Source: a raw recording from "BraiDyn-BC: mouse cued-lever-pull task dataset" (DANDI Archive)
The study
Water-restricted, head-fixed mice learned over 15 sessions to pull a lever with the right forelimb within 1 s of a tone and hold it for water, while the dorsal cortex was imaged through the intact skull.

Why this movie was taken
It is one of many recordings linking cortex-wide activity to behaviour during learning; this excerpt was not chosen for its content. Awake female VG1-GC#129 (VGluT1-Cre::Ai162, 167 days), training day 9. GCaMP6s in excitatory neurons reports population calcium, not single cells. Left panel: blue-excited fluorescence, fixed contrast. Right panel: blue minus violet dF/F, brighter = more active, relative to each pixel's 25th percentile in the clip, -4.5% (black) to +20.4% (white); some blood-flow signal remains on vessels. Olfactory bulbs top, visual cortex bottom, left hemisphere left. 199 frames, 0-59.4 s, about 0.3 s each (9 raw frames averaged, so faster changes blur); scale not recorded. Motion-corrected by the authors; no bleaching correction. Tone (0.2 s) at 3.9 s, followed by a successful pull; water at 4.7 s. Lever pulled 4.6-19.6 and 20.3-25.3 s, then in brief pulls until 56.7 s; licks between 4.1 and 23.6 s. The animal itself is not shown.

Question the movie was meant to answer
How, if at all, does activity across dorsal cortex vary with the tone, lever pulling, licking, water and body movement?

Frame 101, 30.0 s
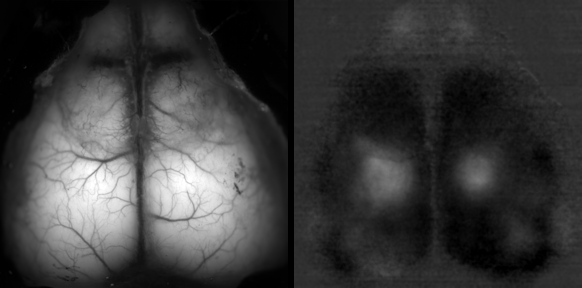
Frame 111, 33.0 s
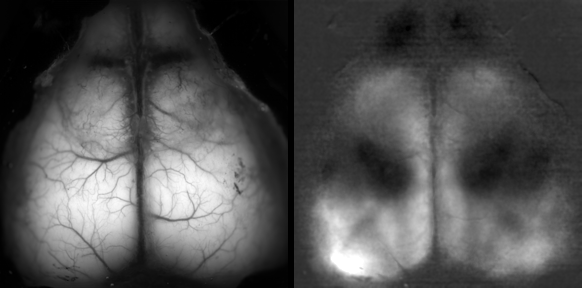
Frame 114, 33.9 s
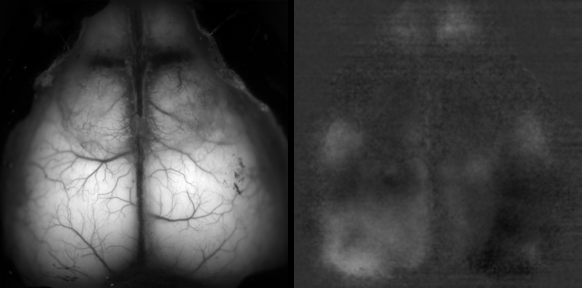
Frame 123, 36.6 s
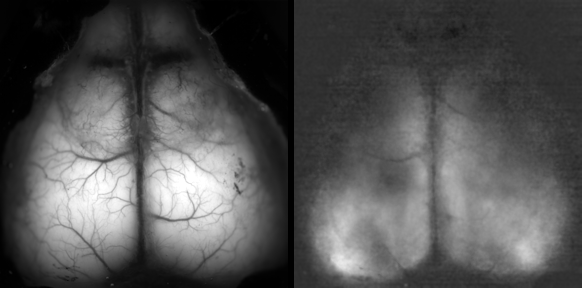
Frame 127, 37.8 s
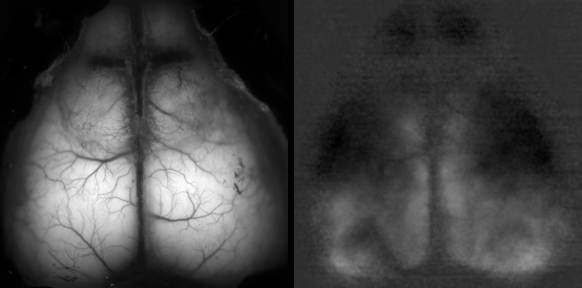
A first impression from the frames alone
Cortical state swings and brief pulls fall into a loose cycle of about 3 s. Inference from the recorded pull times in my notes: after the long holds, pulls begin near 27.6, 28.8, 30.3, 33.6, 36.4, 38.0, 41.5, 44.3, 46.9, 50.2, 53.3 and 56.5 s. From 41.5 s the gaps are all roughly 2.6-3.3 s. Seen in frames: the cortex alternates between midline/visual and lateral/limb states on a similar scale (33.0, 36.6, 40.5, 44.4, 49.2 and 56.7 s against 33.9, 39.0, 42.9, 45.0, 51.9 and 57.6 s). Faint retrosplenial strips return at 59.4 s, about 3 s after the last pull. An infraslow cortical or arousal rhythm could gate when the mouse pulls, the mouse could be timing its own pulls, or each pull could reset the cortex. The notes describe individual swings but not their regular spacing. Few cycles are available, so chance is a real alternative.

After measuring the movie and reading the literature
Early lever pulls match task timer's 3-second wait
In this one-minute clip a mouse's early lever pulls came 1 to 3.5 seconds apart, as expected from a task that postpones the next tone by 3-4 seconds after each early pull, and its cortex switched state at 11 of 12 pulls without a detectable 3-second rhythm of its own.

After two long holds of the lever the mouse makes twelve brief uncued pulls. The reader saw a loose 3 s cycle in pulling and cortex. The two parts fare differently. The decisive test, session-wide intervals with pupil and breathing, cannot be run here.

Pulling is loosely regular: mean gap 2.63 s, CV 0.31, and 3.00 +/- 0.29 s for the last five. Shuffling the same gaps gives as tidy a run of five in 26% of cases. Gaps of 2.6-3.4 s after release make up 6/13 in this clip, 9/14 on day 8 and 2/13 on day 4.

The task supplies a ceiling. Tones come 3-4 s after a trial, and any pull during the wait adds another 3-4 s; in six of six cases the tone came 3.5-4.0 s after the last uncued pull. A stretch without tones therefore cannot contain a long pause, and since the clip is such a stretch, excerpting makes part of the regularity automatic. Whether the mouse also times its pulls is less sure. Day 8 gaps crowd the ceiling more than timer-limited random pulling allows (P <= 0.011 in all 16 settings), helped by bout merging that hides short gaps. Day 9, the clip in question, is compatible with ceiling plus a pause at low pull rates (P = 0.13-0.17), and day 4 does not show it. That the mouse anticipates the tone is inferred.

The cortex switches with the pulls. Medial frontal and retrosplenial cortex are relatively bright before, limb and lateral somatosensory cortex after, 11 of 12 pulls here, 13 of 14 on day 8 and 9 of 13 on day 4, but only 3 of 7 in two other mice. It survives ROI jitter and gap permutation and is present in raw fluorescence. The axis falls with body movement (rho = -0.66), so it largely marks quiet against moving. The rise after a pull hardly depends on the length of the coming gap (slope 0.16, -0.17 to 0.41, 26 gaps), which favours recovery from the last pull over build-up to the next; cause remains untested.

No 3 s cortical rhythm was found on the axis, with or without pulls. Limb cortex alone showed excess power (p = 0.023, uncorrected). A rhythm with 20% of the variance would be missed about half the time.

PMC9671502, opened, reports lever-pull intervals peaking at the 3 s lockout in four of six mice and attributes neural oscillation to repeated pulls. What is left as new is small: one mouse pulling at such spacing where it postpones its own tone. The source paper states the rule but, in what I read, no intervals.

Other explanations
1. Timer ceiling plus a pause after each pull, no learned timing (about 0.3). For: CV 0.33-0.35 expected with a 1 s pause, as in main; day 9 compatible at low rates. Against: low rates (0.2/s or less) make 13 successive gaps under the timer unlikely (<1e-3); day 8 pile-up.
2. Infraslow cortical or arousal rhythm gates pulls (about 0.08). For: half-rise 1.2-1.5 s before pulls in main and day 8; limb band p = 0.023. Against: no peak on the axis, none without pulls. Not excluded: rhythms below about 20% of variance.
3. Each pull resets the cortex, which then recovers (compatible with either pull account; about 0.5 for the cortical part, against 0.15 for build-up timed to the next pull). For: over 26 gaps of 1.5 s or more, rise time after release hardly depends on gap length (slope 0.16, bootstrap 95% -0.17 to 0.41; 0 = recovery, 1 = tied to next pull); by clip 0.42, 0.24, -0.08. Against a pure reset: main's slope is intermediate on 8 gaps, and half-rise scatter is similar from either end (0.39 vs 0.42 s). Axis level before a pull grows with wait (rho = 0.46, p = 0.009, n = 32), which fits either.
4. Chance or picked tail (about 0.12): shuffle 26%, but truncated-null p = 0.034.
5. Blood flow, motion or display: unlikely for the step (raw signal 11/12; ROIs avoid the midline sinus), not excluded for small movement effects.

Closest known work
PMC9671502 (eLife 2022; opened at matched passages) is nearest. Same: head-fixed mice, lever pulls, wide-field calcium imaging; a 3 s minimum between pulls; inter-pull intervals peaked at 3 s in four of six mice; mice moved less before pulls; cortical changes seconds ahead; session-average peak frequencies mostly 0.2-0.6 Hz; oscillations "likely enforced by repetitive and stereotyped recent lever pulls". Differs: no tone, and waiting 3 s earned water; here an early pull postpones the tone. Left as new: only that similar spacing appears in one mouse when the pull is counterproductive, in 2 of 3 clips and beyond the task ceiling firmly in one.
PMC12307678 (opened): task rule, no interval analysis.
PMC11759285 (listing only): rodents update timed lever behaviour. PMC12005370 (listing only): premature responses in rats. PMC13313688 (listing only): retrosplenial cortex and context.

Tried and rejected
A free-running 3 s cortical rhythm (autocorrelation, periodogram with AR1 null, split at 41 s, residual after removing pulls): not found, with limited power. The same spectral test gave an excess in RSP, M2 and visual of other3 (p = 0.010-0.029, uncorrected), a mouse that pulled four times, so some power in this band can occur without rhythmic pulling; its state axis did not (p = 0.50).
A memoryless pull process with no dead time: rejected.
Build-up timed to the next pull as the main account of the cortical rise: my first version left this open; the gap-length test counts against it (slope CI excludes 1).
Visual cortex as part of the midline state in main: not supported, though its step is positive on day 8 (8/14, p = 0.013) and day 4 (10/13, p = 0.019).
Regular pulling on day 4: not found. Pull-locked step in other mice: 3 of 7.
Averaging and excerpting: 0.3 s frames and GCaMP6s smooth away fast changes but cannot create a 3 s cycle. The 25th-percentile baseline is one constant per pixel and cannot either. Excerpting matters: each same-mouse clip begins about 3.9 s before a rewarded tone, and a 60 s clip that is mostly tone-free can only contain short gaps. Bout merging hides short gaps on days 4 and 8.

